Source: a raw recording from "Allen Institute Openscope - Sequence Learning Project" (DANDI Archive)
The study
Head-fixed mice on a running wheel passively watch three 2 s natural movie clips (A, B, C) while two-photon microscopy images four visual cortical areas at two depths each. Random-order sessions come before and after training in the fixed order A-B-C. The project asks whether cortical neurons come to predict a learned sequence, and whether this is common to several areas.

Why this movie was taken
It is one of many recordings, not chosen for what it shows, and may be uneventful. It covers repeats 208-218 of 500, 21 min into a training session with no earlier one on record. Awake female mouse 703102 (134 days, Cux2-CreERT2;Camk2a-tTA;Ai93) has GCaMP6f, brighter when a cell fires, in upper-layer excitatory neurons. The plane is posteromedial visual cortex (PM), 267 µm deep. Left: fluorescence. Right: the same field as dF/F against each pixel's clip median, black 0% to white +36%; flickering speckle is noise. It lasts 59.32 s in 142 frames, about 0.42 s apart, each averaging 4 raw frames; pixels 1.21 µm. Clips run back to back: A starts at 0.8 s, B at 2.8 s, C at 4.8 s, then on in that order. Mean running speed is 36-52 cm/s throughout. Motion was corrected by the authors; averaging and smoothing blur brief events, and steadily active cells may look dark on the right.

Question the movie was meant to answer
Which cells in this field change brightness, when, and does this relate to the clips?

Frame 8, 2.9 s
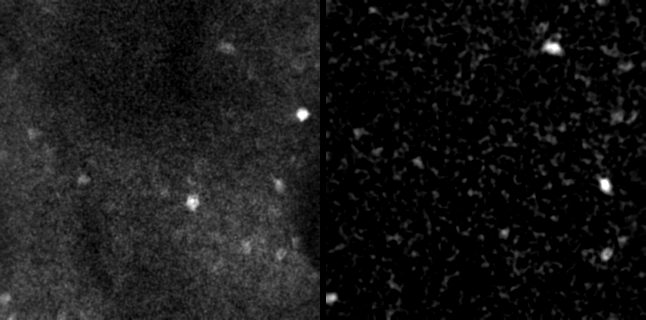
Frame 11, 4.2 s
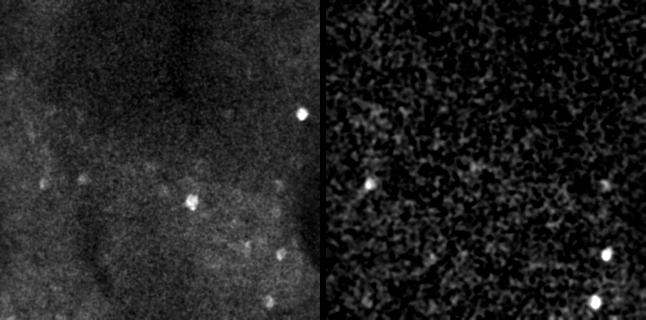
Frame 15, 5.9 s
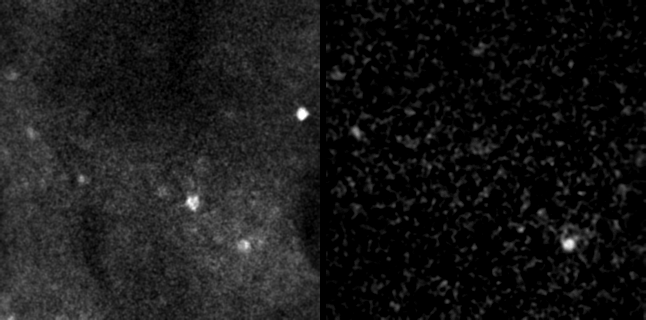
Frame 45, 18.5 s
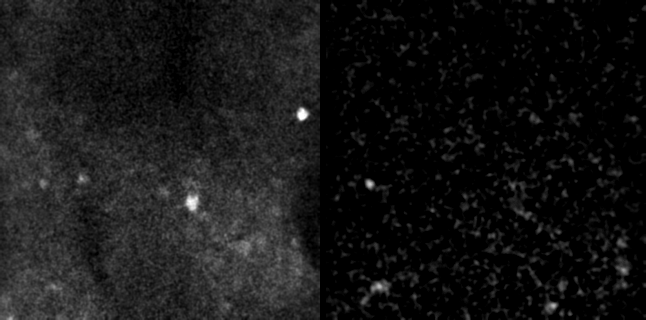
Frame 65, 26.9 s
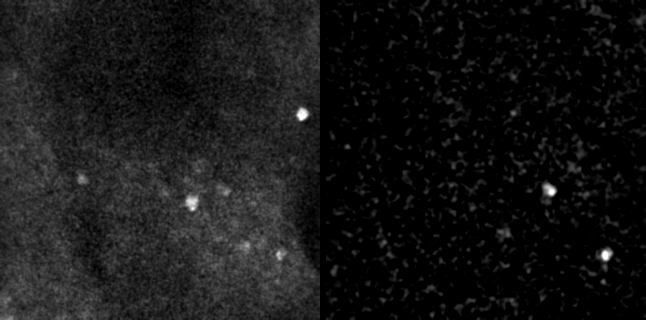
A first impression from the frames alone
A PM neuron fires near the A-to-B change in all ten cycles, and its firing may start in late A rather than in response to B's picture. Seen: the kymograph shows this soma brightening near B's onset in every cycle, weakly at about 15 s, often with a second rise about 1 s into B. From my summary's random-order comparison: the neuron at this position fired at the end of A, even before grey, and gave no clear response to Bs that did not follow A. Inference: either A's closing frames drive it, or it expresses a learned expectation of B, which is the study's central question. The second rise may be a separate response to B's content. With few random presentations and cells matched by position, this is only a lead.

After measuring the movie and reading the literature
A neuron fires as clip A ends
One neuron in a mouse's higher visual area brightened at all ten changes from film clip A to clip B, and after training it brightened at four of five ends of A in random order (two clearly) but at no start of B that did not follow A, so the end of A rather than the picture in B seems to set it off.

A soma beside the large vessel shadow brightens at 10 of 10 changes from clip A to clip B, by 0.19-0.47 dF/F where the noise of the same measure is 0.054. Motion is negligible. As the reader noted, the cycle near 15 s is weak and a second rise often follows: a fit places it 0.8 s after the first, large in 5 of 10 cycles, with the same footprint. The observation is confirmed.

The tests that could not be made, or came out short, come first. No random-order movie from before training exists for this field, so learned expectation cannot be tested. Nor could I show that firing begins before the cut. Stimulus-monitor light leaks into these recordings and serves as a clock, but with its error and several calcium kernels considered, onset in the training movies lies between 0.075 s after and 0.10 s before the light of B. A first, tighter estimate depended on one kernel. Averaging four raw frames is the limit. Onset this early is still awkward for B-driven firing, since AM-PM units lag a film by about 91 ms.

The better evidence is the random-order session after five training sessions. The same cell, placed by local registration, gives 0.201, 0.199 and 0.045 at A-to-grey, 0.133 at A-to-B and -0.018 at A-to-C. Three of five exceed every other transition (maximum 0.049 of 23). B without A before it gives 0 of 6. The contrast holds for every neuropil weight and window tried (p<=0.0046), and only 2 of 43 active cells show it as strongly. The mouse is then still, so running is not needed. In the second training session 9 of 9 tested changes are positive, 7 clearly, though smaller.

So what is seen is one cell whose first rise depends on A having just ended, not on B. The cause is inferred. Content in A's last moments is simplest; an offset response to A is a real rival; expectation of B remains possible but nothing requires it, and the response did not grow between training sessions. Against all A-based readings, A-to-C gave nothing, and two events fell in late C.

The dataset record reports no cell results and no source paper was found. Film-locked firing at fixed moments is well known in AM-PM and V1, and activity before an expected stimulus occurs in naive or untrained animals. This is a new case of a known kind, in one cell of one mouse. The deciding test is this cell at full frame rate in a random session before training.

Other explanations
1. Response to the end of A or the cut itself (offset/transition), about 20%. For: A-to-grey responses; onset is near-simultaneous with the light change and several kernels put it just after. Against: usual AM-PM latency of 91 ms is later than most fits; A-to-C gave nothing; cuts not after A give nothing.
2. Learned expectation of B, about 12%. For: fires when B is replaced by grey, after five training sessions. Against: nothing requires it, and the response is smaller in the second training session (0.09-0.40 against 0.19-0.47). The decisive test, a random session before training, could not be run: no such movie of this field is listed.
3. Response to B's picture, about 2% for the first rise. Against: 0 of 6 for B not after A, and A-to-grey responses. For the second rise it is possible: one weak event (0.13, footprint r=0.63) is 0.77 s into a B after grey, 0.064 in the 0.5-1.3 s window; the other five are -0.035 to 0.02.
4. Artefact, about 1%: leak is about 2% and subtracted (result unchanged with no subtraction), motion is small, footprint is soma-shaped. Frame averaging cannot create a rise locked to A-to-B, but it is what blurs the onset.
5. Running: the mouse runs here and is still in the random session, so running is not needed.

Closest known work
PMC10619982 (opened, passages read), the nearest: firing in short segments of a repeated film in 97% of LGN, V1 and AM-PM units; AM-PM latency 91 ms. Same: passive mice, PM included, a cell firing at set moments, often several. Differs: one continuous film, not reordered clips with different successors. 
PMC8397750 (opened, passages): V1 layer 2/3 imaging; firing episodes fixed in time but varying in gain over weeks. Same: fixed timing, changing size. Differs: V1, no reordering.
PMC10849505 (opened, passages): V1 trained on ABCD gratings; after training more cells are active just before the next element; ramping before the next sequence existed at baseline. Differs: gratings, V1, has the baseline missing here.
PMC13496207 (opened, passages): pre-stimulus ramping in visual and parietal cortex exists in naive mice. Differs: brief audiovisual stimuli with gaps.
Left as new: only this one PM cell's dependence on the preceding clip.

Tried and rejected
A claimed lead of the cell over B's light: withdrawn after the joint test with varied calcium kernels and propagated clock error. Tissue brightness as a neural onset marker: rejected, since vessel shadows carry the same signal and it recurs in another mouse. The 687158 movies do not show this waveform (r near 0), so the leak is not universal, and in the random PM movie brighter tissue carries somewhat more of it (slope to 1.28), so some neural signal is mixed in. Light lag fitted inside single training movies: poorly determined (0.15-0.55 s). Onset counts over all detected peaks: mostly noise. Confusion with the active cell 25 px below: excluded by local registration. Circular shifts: uninformative for a periodic stimulus.

